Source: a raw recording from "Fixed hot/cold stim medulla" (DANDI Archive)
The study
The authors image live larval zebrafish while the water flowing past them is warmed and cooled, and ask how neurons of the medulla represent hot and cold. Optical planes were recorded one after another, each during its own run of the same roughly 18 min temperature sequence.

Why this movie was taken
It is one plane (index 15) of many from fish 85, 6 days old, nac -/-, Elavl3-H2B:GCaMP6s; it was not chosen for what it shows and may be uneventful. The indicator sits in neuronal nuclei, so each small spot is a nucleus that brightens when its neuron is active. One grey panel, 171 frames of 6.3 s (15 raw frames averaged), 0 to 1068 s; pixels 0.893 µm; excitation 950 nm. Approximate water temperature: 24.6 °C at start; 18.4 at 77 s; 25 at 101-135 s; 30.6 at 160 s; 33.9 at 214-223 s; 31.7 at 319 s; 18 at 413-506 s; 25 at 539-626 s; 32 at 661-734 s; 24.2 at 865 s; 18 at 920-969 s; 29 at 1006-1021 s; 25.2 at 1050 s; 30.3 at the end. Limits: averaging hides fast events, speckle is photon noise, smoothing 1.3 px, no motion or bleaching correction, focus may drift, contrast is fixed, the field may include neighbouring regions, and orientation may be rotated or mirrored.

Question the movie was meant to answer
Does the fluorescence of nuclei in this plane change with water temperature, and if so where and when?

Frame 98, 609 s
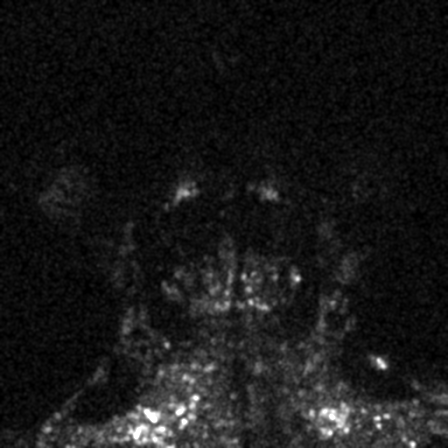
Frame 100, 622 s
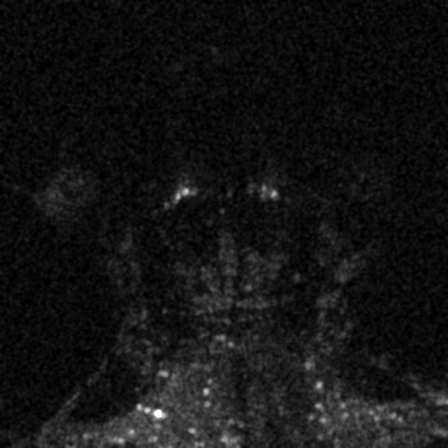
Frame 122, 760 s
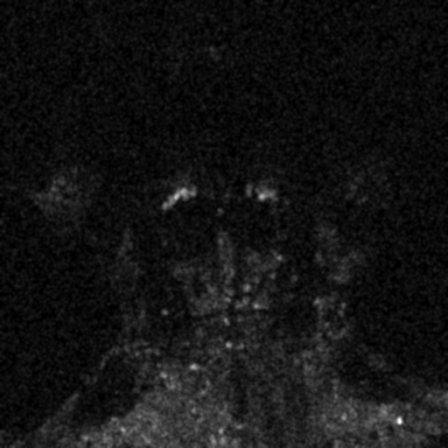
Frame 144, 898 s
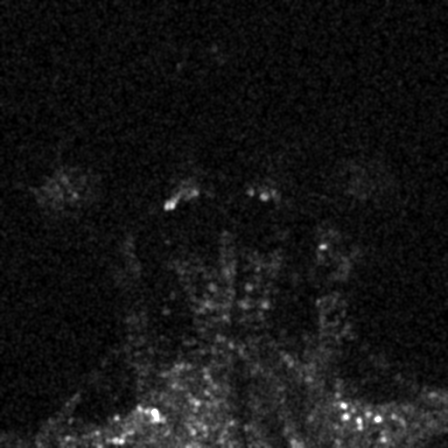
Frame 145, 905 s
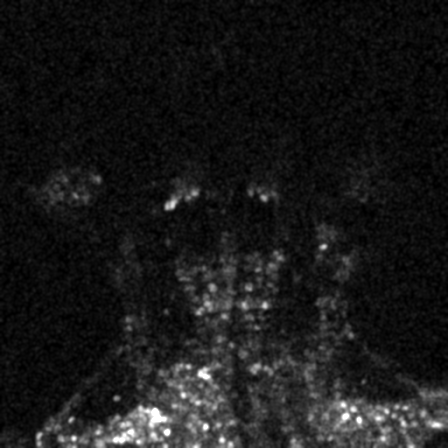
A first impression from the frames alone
The 1005 s 'warming' response shares its paired clusters with the steady-temperature burst at 609 s. At 609 s, in steady 25 °C water, a compact group lights on each side of the broad tissue together with the column. At 1005 s, during fast warming, similarly placed groups light on both sides, unlike the mainly one-sided pattern at 163, 214 and 1068 s. One of the groups also remains at 729 s, just after the 722 s burst, and lies near the brightest cold cluster of 396 and 905 s. This suggests a shared arousal or premotor node that several drives can engage, and that 1005 s may contain a swim as well as, or instead of, a warming response. The node and its role are inference.

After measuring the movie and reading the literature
One warming response partly repeats an earlier brain burst
In one of the recordings of a young zebrafish, the flash of brain activity during one of five warmings looked more like two brief bursts seen in steady water than like the other four warmings, so it probably mixed a burst of the fish's own activity, perhaps a swim attempt, with a real response to warmth.

The missing test comes first: no tail or motor record exists in the files, so calling the bursts swims is inference. The central claim concerns one event in one plane of one fish.

Most warmings in this plane evoke the midline column plus scattered cells, mainly on one side of the broad tissue. Twice, at 609 s (steady 25 °C) and 722 s (steady 32 °C), a different pattern lights compact groups on both sides together with the column. The first reader proposed that 1005 s shares these groups. It does: right-to-left change is 0.82 there, 1.65 and 0.55 in the two bursts, and at most 0.41 in six warming frames.

Over 466 registered spots, the 1005 s pattern correlates 0.62 and 0.79 with the bursts and 0.31-0.58 with the six warming frames. A joint fit gives burst 0.71 and warming 0.19. With the 609 s burst alone as template it gives 0.56 and 0.35 with overlapping intervals. Of 31 active spots, 11 were shared only with bursts, 4 only with warmings and 11 with both. So the event is a mixture, probably more burst than warming.

Several measurements weaken this. The 609 s comparison alone does not statistically beat the most similar warming, 647 s. In plane 8 the 1005 s frame fits burst and warming about equally and looks most like that plane's 647 s warming. In plane 14 ordinary warmings brighten both sides, and the response to this ramp comes at 1023 s and is warming-like. A dominant burst at 1005 s therefore repeats in none of the five other movies. That suits a chance event in one run but cannot prove it.

Processing could matter. Averaging 15 raw frames (6.3 s) can merge separate events, so 'mixture' may mean two events in one window. A single plane cannot exclude focus change. Contrast clipping affects the left cluster in cold (up to 27% of pixels). Drift is unlikely to create the result: at 1005 s the tissue sits where it does in other warmings, about 5 px from quiet.

The wider 'node' used by cold as well is not supported. Inside the clusters the 1005 s pattern resembles cold no better than wrong-place controls do; saturation and focus prevent concluding that the cells differ.

Neurons active in spontaneous and evoked swims (PMC10545542) and stimulus-motor mixing (PMC6134141) are established with tail recording. No source paper was found; the record mentions no bursts. What remains new is one example, and a caution: thermal trials averaged without behaviour may include bursts.

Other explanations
1. A purely thermal response specific to fast warming from cold, about 18%. For: r 0.58 with f104; plane 8's f161 is closest to f104 (0.77); plane 14's warmings are two-sided. Against: the pattern occurs at 609 s in steady 25 °C and 722 s in steady 32 °C; the f98 template gives 31 at f161 but at most 3.1 at the six warming frames; plane 14 shows nothing at f159-162 under the same ramp.
2. Residual cold fluorescence as main cause, about 3%. For: cold-decay weight 0.24. Against: clusters had fallen by f159 and rose again.
3. Focus, drift or within-frame motion, about 3%. For: 5 px temperature-linked shift; focus not corrected. Against: f161 shares its shift with warmings (f27, 171 +5; f105 +6), not with f98 (-2) or f116 (0); spots brighten individually and decay over frames.
4. Flow or mechanical disturbance startling the fish: not excluded and compatible with a burst. Bright frames near 580-609 s occur in several runs but at different times and with no proven common pattern.

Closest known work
PMC10545542 (opened at passages), the nearest: in larval zebrafish, vigor-correlated locomotor-region neurons are active in both spontaneous and visually evoked swims, proposed to act independently of sensory context. Same: brainstem cells recruited with and without a stimulus. Differs: tail recorded, visual stimulus, identified locus, 31 fish; here one event, thermal stimulus, no tail record, unidentified cells.
PMC6134141 (opened at passages): hindbrain imaging with tail recording found one swimming cluster and three stimulus clusters, one looking like a mixture because stimulus and swimming coincide. Same: the mixing problem. Differs: visual motion.
PMC12393609 (search abstract only, not opened): brain-wide imaging with sensory stimulation.
What is left as new: only the example, a probable burst inside one thermal trial.

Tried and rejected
First registration on linear intensity under-corrected warm frames (about 2 px instead of 5) and gave f161 r 0.41 and 0.52 with bursts, 0.57 with f104; replaced by log band-passed registration. Patch registration saturated at its 5 px limit at f161. Shift-tolerant image correlation, f161: f116 0.76, f98 0.67, warmings 0.32-0.51. My earlier claim that cold is anticorrelated within the 12 cluster ROIs (-0.21 to -0.69) is withdrawn: with local shifts allowed it is near the null, and cold frames are partly saturated. My earlier statement that plane 14 lacks a 1005 s response is narrowed: nothing at f159-162, but a warming-like event at f164. A check returned nothing and was rerun as checks. Anatomy and motor origin could not be tested.

